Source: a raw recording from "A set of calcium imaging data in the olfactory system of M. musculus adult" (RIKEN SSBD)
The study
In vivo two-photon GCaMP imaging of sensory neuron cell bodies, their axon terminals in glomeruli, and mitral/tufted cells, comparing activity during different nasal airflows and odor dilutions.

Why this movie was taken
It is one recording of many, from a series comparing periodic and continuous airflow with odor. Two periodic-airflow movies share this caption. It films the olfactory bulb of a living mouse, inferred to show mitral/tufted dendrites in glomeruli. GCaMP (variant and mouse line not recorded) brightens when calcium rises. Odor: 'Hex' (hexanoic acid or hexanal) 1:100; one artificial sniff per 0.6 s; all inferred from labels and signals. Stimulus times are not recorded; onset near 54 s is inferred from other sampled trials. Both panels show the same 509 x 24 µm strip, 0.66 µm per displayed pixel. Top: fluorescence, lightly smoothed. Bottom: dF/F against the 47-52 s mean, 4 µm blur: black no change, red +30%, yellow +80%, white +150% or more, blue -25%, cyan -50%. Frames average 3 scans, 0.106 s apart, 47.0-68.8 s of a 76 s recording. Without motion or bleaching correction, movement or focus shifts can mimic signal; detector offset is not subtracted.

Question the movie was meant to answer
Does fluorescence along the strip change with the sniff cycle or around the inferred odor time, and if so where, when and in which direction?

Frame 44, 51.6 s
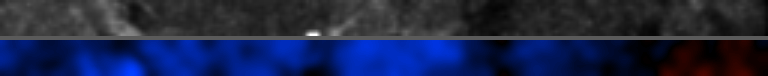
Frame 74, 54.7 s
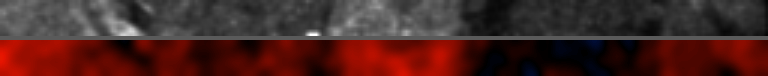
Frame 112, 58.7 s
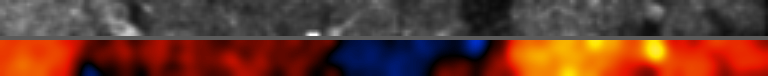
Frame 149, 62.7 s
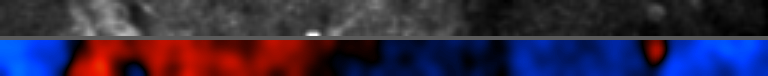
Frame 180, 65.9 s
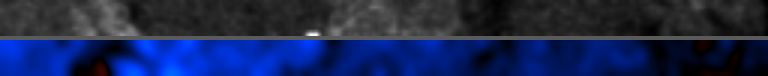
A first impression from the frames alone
A cell-sized spot is suppressed throughout the odor, beside the most excited tissue. Seen: one compact spot, roughly 10-15 µm across, stays about 10-25% below its pre-odor average in nearly every sampled odor frame (55.7-60.7 s). This holds even at 60.7 s, when the zone and patch beside it are strongly raised. The dip fades to near baseline once the odor pulses stop, and no comparably persistent spot stands out there before odor. My notes did not mention it. Scattered light from the excited zone would push it up, so the decrease is hard to explain as contamination. Inference: a tonically active juxtaglomerular cell or a process may be inhibited by the recruited glomerulus, which would be center-surround inhibition at cell scale. Caution: resting signal in the gap is low, so a small absolute change, a vessel or a local shift gives a large ratio.

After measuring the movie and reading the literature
Odor dims a sniff-pulsed cell beside excited tissue
In a living mouse's olfactory bulb, one small cell-like body that brightened with each artificial sniff of clean air became about a third dimmer while an odor was given, in both pulsed-air trials, although the tissue on both sides of it became brighter.

Limits first. This is one cell-sized body in one mouse, at the edge of the strip. An axial focus shift cannot be tested, cell identity and inhibition cannot be tested, and a stronger claim I first made, that the cell uncouples from its neighbor's pulsing, failed a check.

What is seen: a round body about 10 µm across lies in the dark gap. In 2 of 2 periodic-air trials its raw fluorescence falls in odor (107 to 72, 101 to 71), while the tissue on both sides brightens. Of 1,116 windows along the strip, it falls most in both trials. The fall takes two to three sniffs and mostly, not fully, reverses. In 0 of 2 continuous-air trials does the raw signal fall (70 to 81, 76 to 94); there the body is already dim.

Before odor the body pulses with each sniff in both periodic trials. Scattered light from the airflow patch does not account for this: in continuous-air trials an equally large patch pulse during odor moves the spot by only 4-6 units, against 23-24 here. In odor its raw pulsing is smaller (24 to 16, 23 to 14) but still follows the patch (r = 0.89, 0.86). Background subtraction makes the pulsing seem nearly absent, yet the answer changes with the background chosen. So mean dimming is firm, reduced pulsing is likely, and loss of pulsing is unproven.

Could processing have made it? The 4 µm blur and ratio display exaggerate small absolute changes, but the fall is present in gray-level data. Frame averaging (0.106 s) samples each 0.6 s sniff five to six times. The strip is one scanned line region, so the body is incomplete and depth changes are invisible. Gray values are lightly smoothed and 8-bit. In-plane shifts up to 2 µm do not reproduce the size; a few other bright objects also lose contrast.

The best explanation is reduced activity of one juxtaglomerular cell (about 0.7). Whether local inhibition or less sensory drive is the cause is untested. Flow type may be confounded with recording order, and absence under continuous flow may be a floor effect.

The kind is known. Homma et al. 2013 (PMC3578271) report odor-inhibited, continuously active juxtaglomerular cells with slow calcium falls, and respiration-locked spiking in most recorded cells. What remains new is one example viewed under pulsed and continuous air. The probable source paper could not be opened. More cells, interleaved flow types and a depth reference would decide it.

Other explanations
1) Axial focus shift, about 0.15. Cannot be tested: no structural dye or depth stack. In-plane registration finds 0.1 pixel or less on the flanks; 1-pixel simulated shifts lower core only to 93 in Hex_40 and about 90 in Hex_39, against 72 and 71 seen. In the local-contrast test, the spot changes most of 43 bright objects in Hex_40 (ratio -0.28), but a few others, mostly at strip edges, also fall (0.19, 0.33, 0.52, 0.76); most of those listed rise. The Hex_39 list was cut off. This does not exclude a local axial shift.
2) Reduced sensory drive to this cell (receptor-level masking or changed airflow) instead of local inhibition, about 0.3 as a cause of real dimming. The adjacent patch pulses more in odor, but the cell's parent glomerulus is unknown.
3) Scattered light or background subtraction, below 0.05 for the mean drop, which is in raw signal; but it could produce the apparent loss of correlation, which is therefore not claimed.
4) Vessel or blood-flow change, about 0.05; no reference channel.
5) Slow drift or bleaching, about 0.05: a mild decline (core about 90 late; patch 220 to 197) explains part of the incomplete recovery, not the step down and partial return.
6) Noise, below 0.02.

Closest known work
Nearest, PMC3578271 (Homma 2013; passages opened): INHIBITED juxtaglomerular cells in mouse; 7 of 7 tested continuously active; odor cut firing by a median 88% with a typically slow-onset calcium fall; background spikes respiration-locked in 12 of 13 recorded cells; attributed to glomerular circuitry. Same: odor-suppressed, ongoing juxtaglomerular signal. Differs: free breathing, synthetic dyes, often rapid recovery, inhibited cells not clustered near ON glomeruli. What is left as new: one example followed under pulsed and continuous airflow.
PMC6597857 (Short and Wachowiak 2019; passages opened): artificial inhalation, GCaMP6f; sparse suppressed mitral/tufted responses (8 of 93, 5 of 240), detection dependent on baseline. No continuous-flow comparison in passages read.
PMC7378796 (passages opened): sniff-locked GCaMP6f in projection neurons; cites sniff-locked juxtaglomerular cells.
PMC13116878 (passages opened): basal, partly airflow-driven glomerular activity, said to allow graded decreases; glomerulus scale.
PMC6367436, PMC7335155 (not opened, search abstracts only): lateral inhibition; odor antagonism at receptors.

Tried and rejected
Rejected as a finding: decoupling from the patch. Raw correlation stays 0.86-0.89 in odor; the low values after subtracting tissue below reflect that tissue's own odor pulsing (13.5 in both trials). Also against a complete loss of pulsing: with 'left' background, amplitude rises in odor (3.2 to 11.8, 3.1 to 17.1) with negative correlation, as it also does in the continuous trials, so this background is unusable for pulsing; contamination-model amplitude falls from 18-21 to 6-9 but does not reach zero, against 4-10 in the continuous trials in odor.
Against 'no suppression in continuous flow': with gaplow or left background those trials show small falls (11.7 to 5.7, 18.1 to 10.1 in Hex_38; 9.9 to 4.5, 19.3 to 10.0 in Hex_37).
Registration: no shift large enough; the 140-170 column window gave 0.25 pixel in odor in both periodic trials and left columns drift up to 0.5 pixel late.
Not unique as a direction of change: a weaker dip at column 29 in both periodic trials (-13%, -22%), one at column 34 in continuous trials, and one on an oblique process at column 166 (-13%, -14%).

